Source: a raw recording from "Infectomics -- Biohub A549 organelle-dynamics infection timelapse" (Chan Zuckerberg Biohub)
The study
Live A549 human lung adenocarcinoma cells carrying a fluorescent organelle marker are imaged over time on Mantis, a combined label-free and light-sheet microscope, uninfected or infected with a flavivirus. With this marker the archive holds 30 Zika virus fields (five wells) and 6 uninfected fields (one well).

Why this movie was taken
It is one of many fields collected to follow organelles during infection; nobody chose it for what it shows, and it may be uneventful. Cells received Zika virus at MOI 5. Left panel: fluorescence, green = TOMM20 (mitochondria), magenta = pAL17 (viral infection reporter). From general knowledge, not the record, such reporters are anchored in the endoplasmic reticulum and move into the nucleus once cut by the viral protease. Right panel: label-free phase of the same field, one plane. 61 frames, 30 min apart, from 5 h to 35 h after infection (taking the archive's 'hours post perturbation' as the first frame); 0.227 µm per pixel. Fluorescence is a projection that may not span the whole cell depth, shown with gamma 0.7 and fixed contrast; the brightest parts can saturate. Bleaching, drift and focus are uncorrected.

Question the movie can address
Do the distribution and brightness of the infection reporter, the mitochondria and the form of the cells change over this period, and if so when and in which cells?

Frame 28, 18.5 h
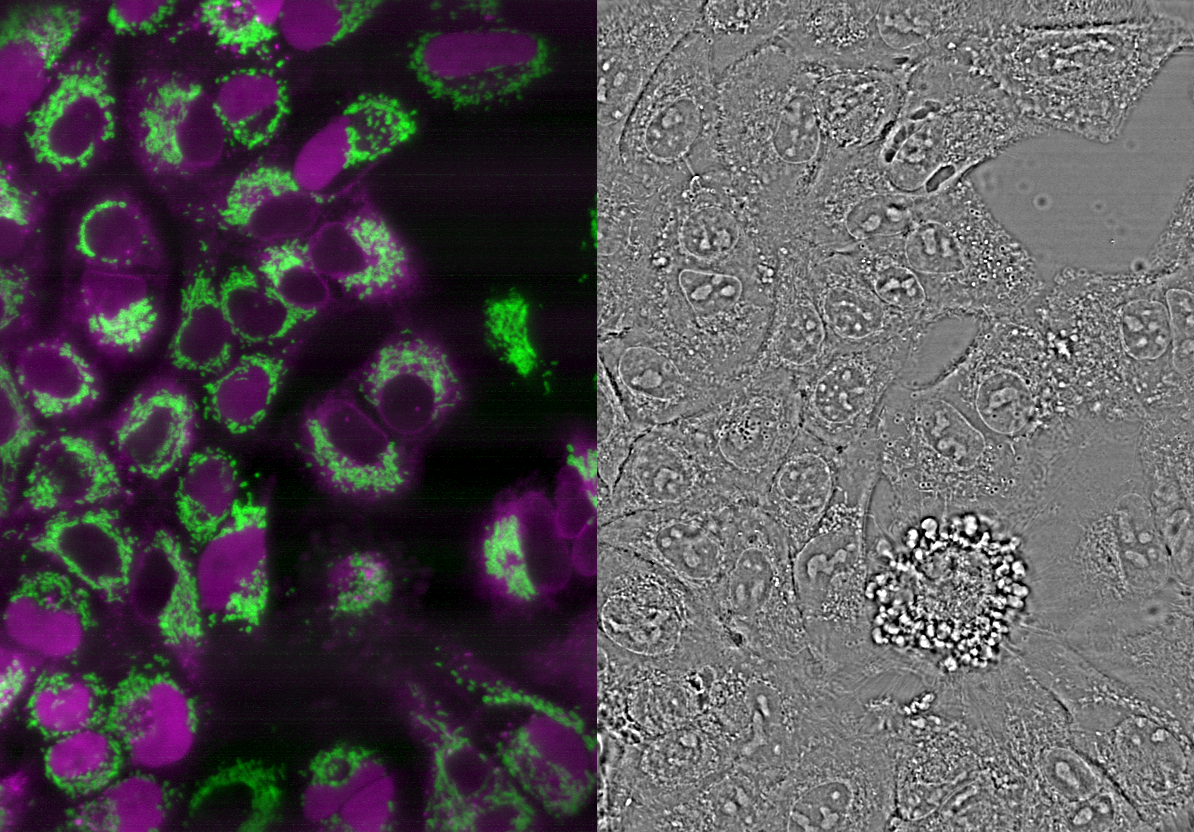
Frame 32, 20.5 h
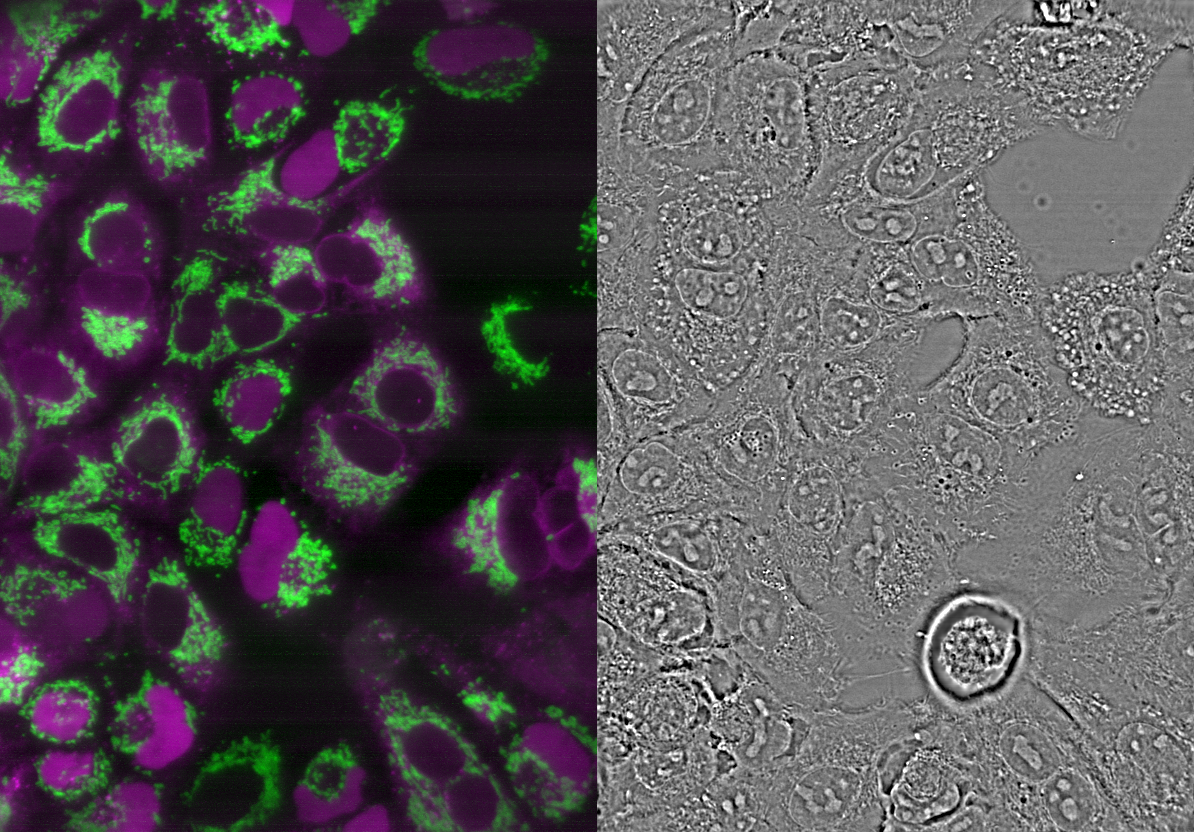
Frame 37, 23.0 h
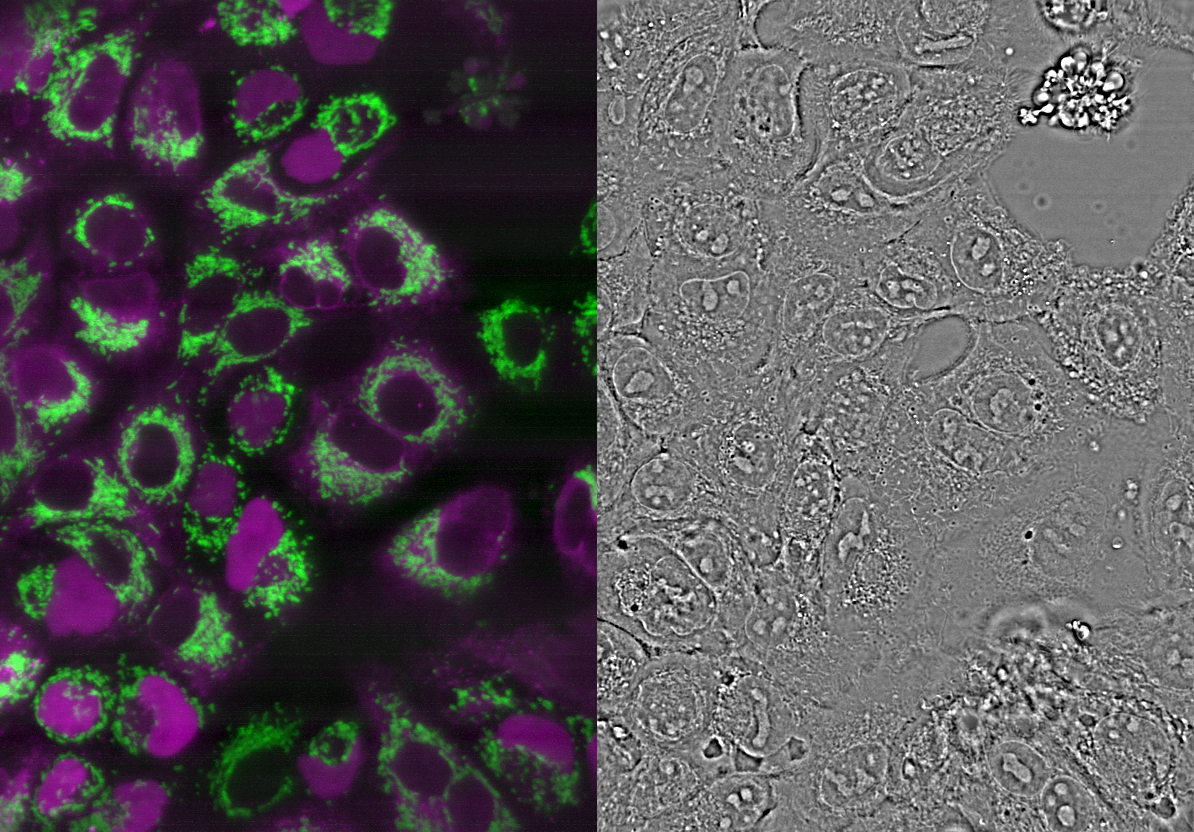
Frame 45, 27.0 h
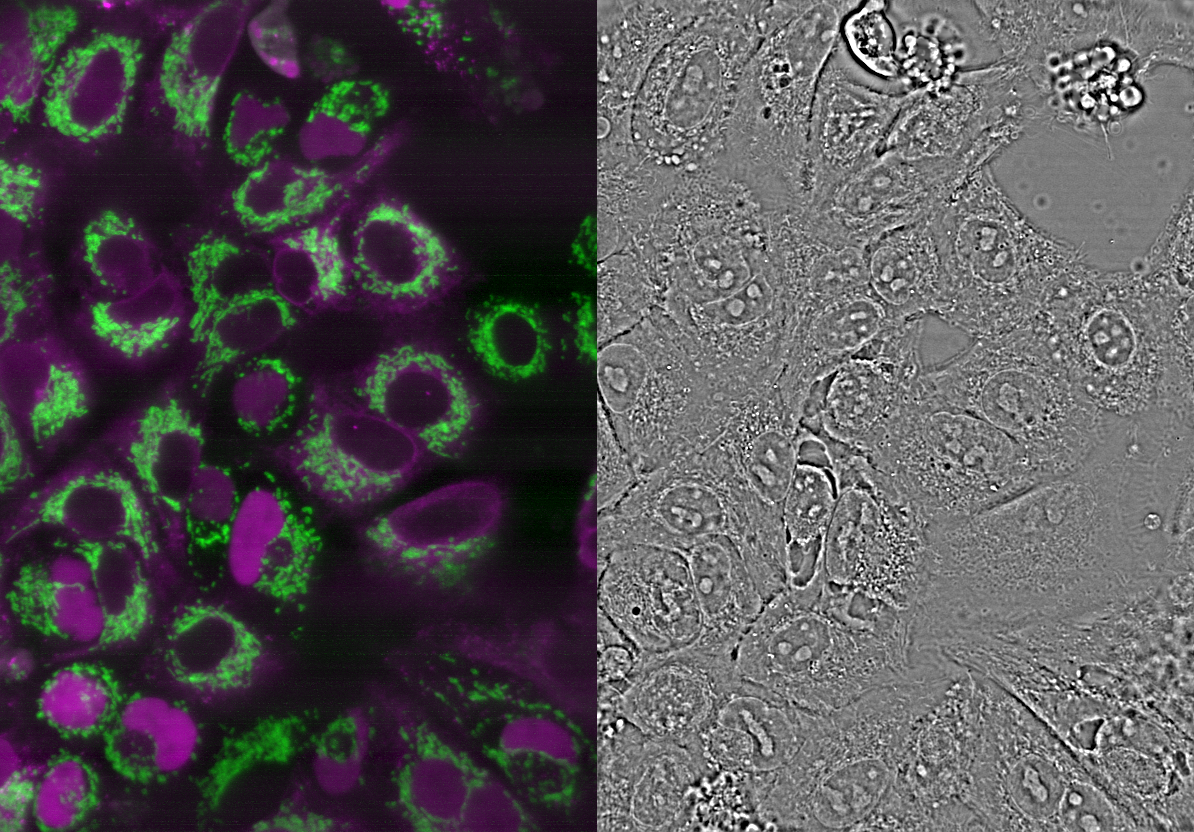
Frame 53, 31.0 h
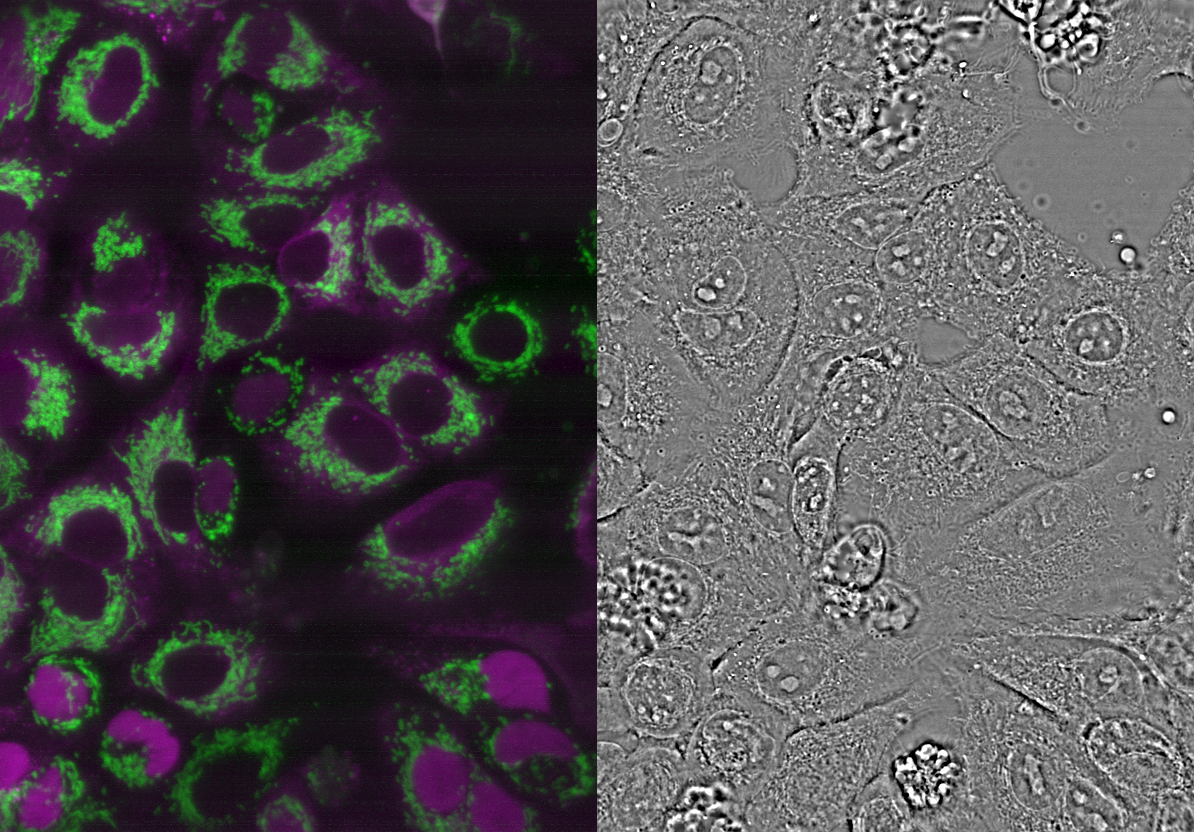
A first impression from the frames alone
Mitochondria form a cage around a rounded, mitochondria-free compartment beside the reporter-filled nucleus. In the slender cell, mitochondria pressed into the nuclear hollow open by about 25.5-27 h into a ring around a small round area with faint pAL17, and the ring tightens by 29-29.5 h before collapse. The upper reporter-bright cell seems to show a similar ring beside its displaced nucleus. The lower-right cell has a mitochondrial ring around a dim void at 29-29.5 h, and at 30.5 h a much larger bright nucleus lies beside a mitochondrial cluster. The void may therefore have been a juxtanuclear compartment, not an emptied nucleus, which would change the earlier refilling reading for that cell. Other work describes Zika gathering ER into a juxtanuclear compartment that deforms the nucleus; that this is the same structure, excluding mitochondria and growing before death, is inference.

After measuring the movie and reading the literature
Mitochondria ring a probable Zika factory beside nucleus
In about half of the Zika-infected lung cells whose reporter had filled the nucleus (12 of 22 at 25 hours), mitochondria formed a shell around a rounded, grainy body beside a dented nucleus, most likely the virus's already known membrane factory.

What cannot be tested here comes first: no ER, dsRNA, viral protein or vimentin marker and no depth stack is available, so the identity of the structure is inferred. One part of the first reading, growth before death, came out against it.

The mitochondrial cages themselves are real. At 25 h, 12 of 22 whole cells with reporter-filled nuclei in four Zika fields have one, by unblinded eye; 10 of 22 do not clearly. In the slender cell a one-sided mitochondrial mass hollows between about 19.5 and 22.5 h and stays hollow until collapse at 30.5 h. The upper cell does so from 15 to 23 h.

The body is not a nucleus. In phase it is rounded and granular, with nucleoli only in the dented nucleus beside it. In the lower-right cell, ring, void and bright nucleus coexist at 30 h as the nucleus comes into plane, so the 'emptied and refilled nucleus' reading is not needed there.

The pattern recurs in all three other Zika wells opened and was not seen in two uninfected fields of one well, where one-sided masses are filled. Inside/shell green was 0.46-0.71 in six control masses and 0.17-0.53 in ten cages, overlapping slightly, with hand-picked sites. In an earlier version one chosen Zika cell gave 1.04. Reporter inside the void was above that outside early on, but faded later and is matched in control masses, so it says little. Phase texture did not separate voids from nuclei. Projection could hollow a mass artificially, but the independent phase plane shows the body too; whether the shell is closed in depth is unknown.

The best explanation is the known perinuclear Zika replication factory. Nearest in print, electron microscopy of Zika-infected glioblastoma cells says mitochondria surround factories but are not inside. Flavivirus ER clusters converge beside the nucleus in live cells, and most Zika-infected A549 cells have one-sided replication clusters at 24 h, argued to be aggresome-like. An aggresome component cannot be separated here.

Growth before death fails: ring radius shows no trend in the slender cell, and one B4 cell keeps a cage from about 25 to 34 h.

What is left as new is live timing in two tracked A549 cells, beside a protease reporter. Fixing matched cells for dsRNA, NS3, ER and vimentin, and viewing the unprojected stack, would settle identity.

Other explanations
1. Emptied or second nucleus: about 3%. Against: ring, void and filled nucleus coexist at 30 h; no nucleoli in voids. For: phase texture number does not separate them.
2. Aggresome at the centrosome: about 30% as an added component, under 10% as the whole. The A549 paper argues the two coincide. Untested: needs vimentin, ubiquitin.
3. Ordinary centrosome/Golgi zone enlarged by cell rounding or position: about 7%. Control cells have one-sided masses, one with a small reporter-rich core, but filled in and without dented nuclei. It may be the seed site.
4. Projection or focus gap: under 5%. A projection that omits upper or lower slices could hollow a mass; phase, an independent single plane, shows a matching body in several cells and wells. The depth extent of the shell (ring or closed sphere) is untested.
5. General dying-cell change: about 5%. Against: one B4 cell carries it about 9 h and one B3 cell 10 h or more without collapse.
6. Reporter cleavage or overexpression effect without a factory: low but untestable here, because uninfected cells have no cleaved reporter.
Explanations 2 and 1 overlap with the best one only for the aggresome, so figures need not sum to one.

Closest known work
PMC8435300 (opened in passages): nearest. Zika in glioblastoma line #12537, TEM: mitochondria surround viral factories and are not inside; in line #15747 they lie close to altered ER. Same arrangement (Fig. 2a caption); fixed, other cells, no time course. Left as new: live timing in A549 relative to reporter-filled nuclei.
PMC5915449 (opened in passages): Zika in Vero 76, TEM: mitochondria aggregate close to factories along the nuclear edge (Fig. 3c-d captions). Fixed.
PMC13288479 (opened in passages): West Nile and Zika in A549: one-sided clusters with vimentin cage; in West Nile-infected A549 most mitochondria condensed and colocalised with the cluster by 30 h. Same line; colocalised rather than a shell; fixed.
PMC10754076 (opened in passages): live flavivirus ER clusters converge into a perinuclear compartment; no mitochondrial shell in the passages read.
PMC13517270 (opened in passages): Zika compartment toroidal around the centrosome, microtubules on its surface. The central mitochondria in some cages may fit; inference.
PMC10766649 (opened in passages): cytoskeletal cages.
PMC3447744 (abstract only): cytomegalovirus, kidney-shaped nucleus round an assembly body.

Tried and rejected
Void as emptied nucleus: rejected for the lower-right cell. Growth before death: no trend, long-lived cage in B4. Automatic tracking drifted off several cells; numbers not used. Wide-refinement discs missed several control masses; one Zika cell gave 1.04 and was not carried into a check, and two gave no result. Reporter-negative cells in the Zika fields were tried in a check, but most discs missed the mass, so no comparison with them is claimed. Automatic nuclear solidity was not comparable, as it captured bright ER in controls. Phase texture did not discriminate. Reporter excess in the void is not specific.

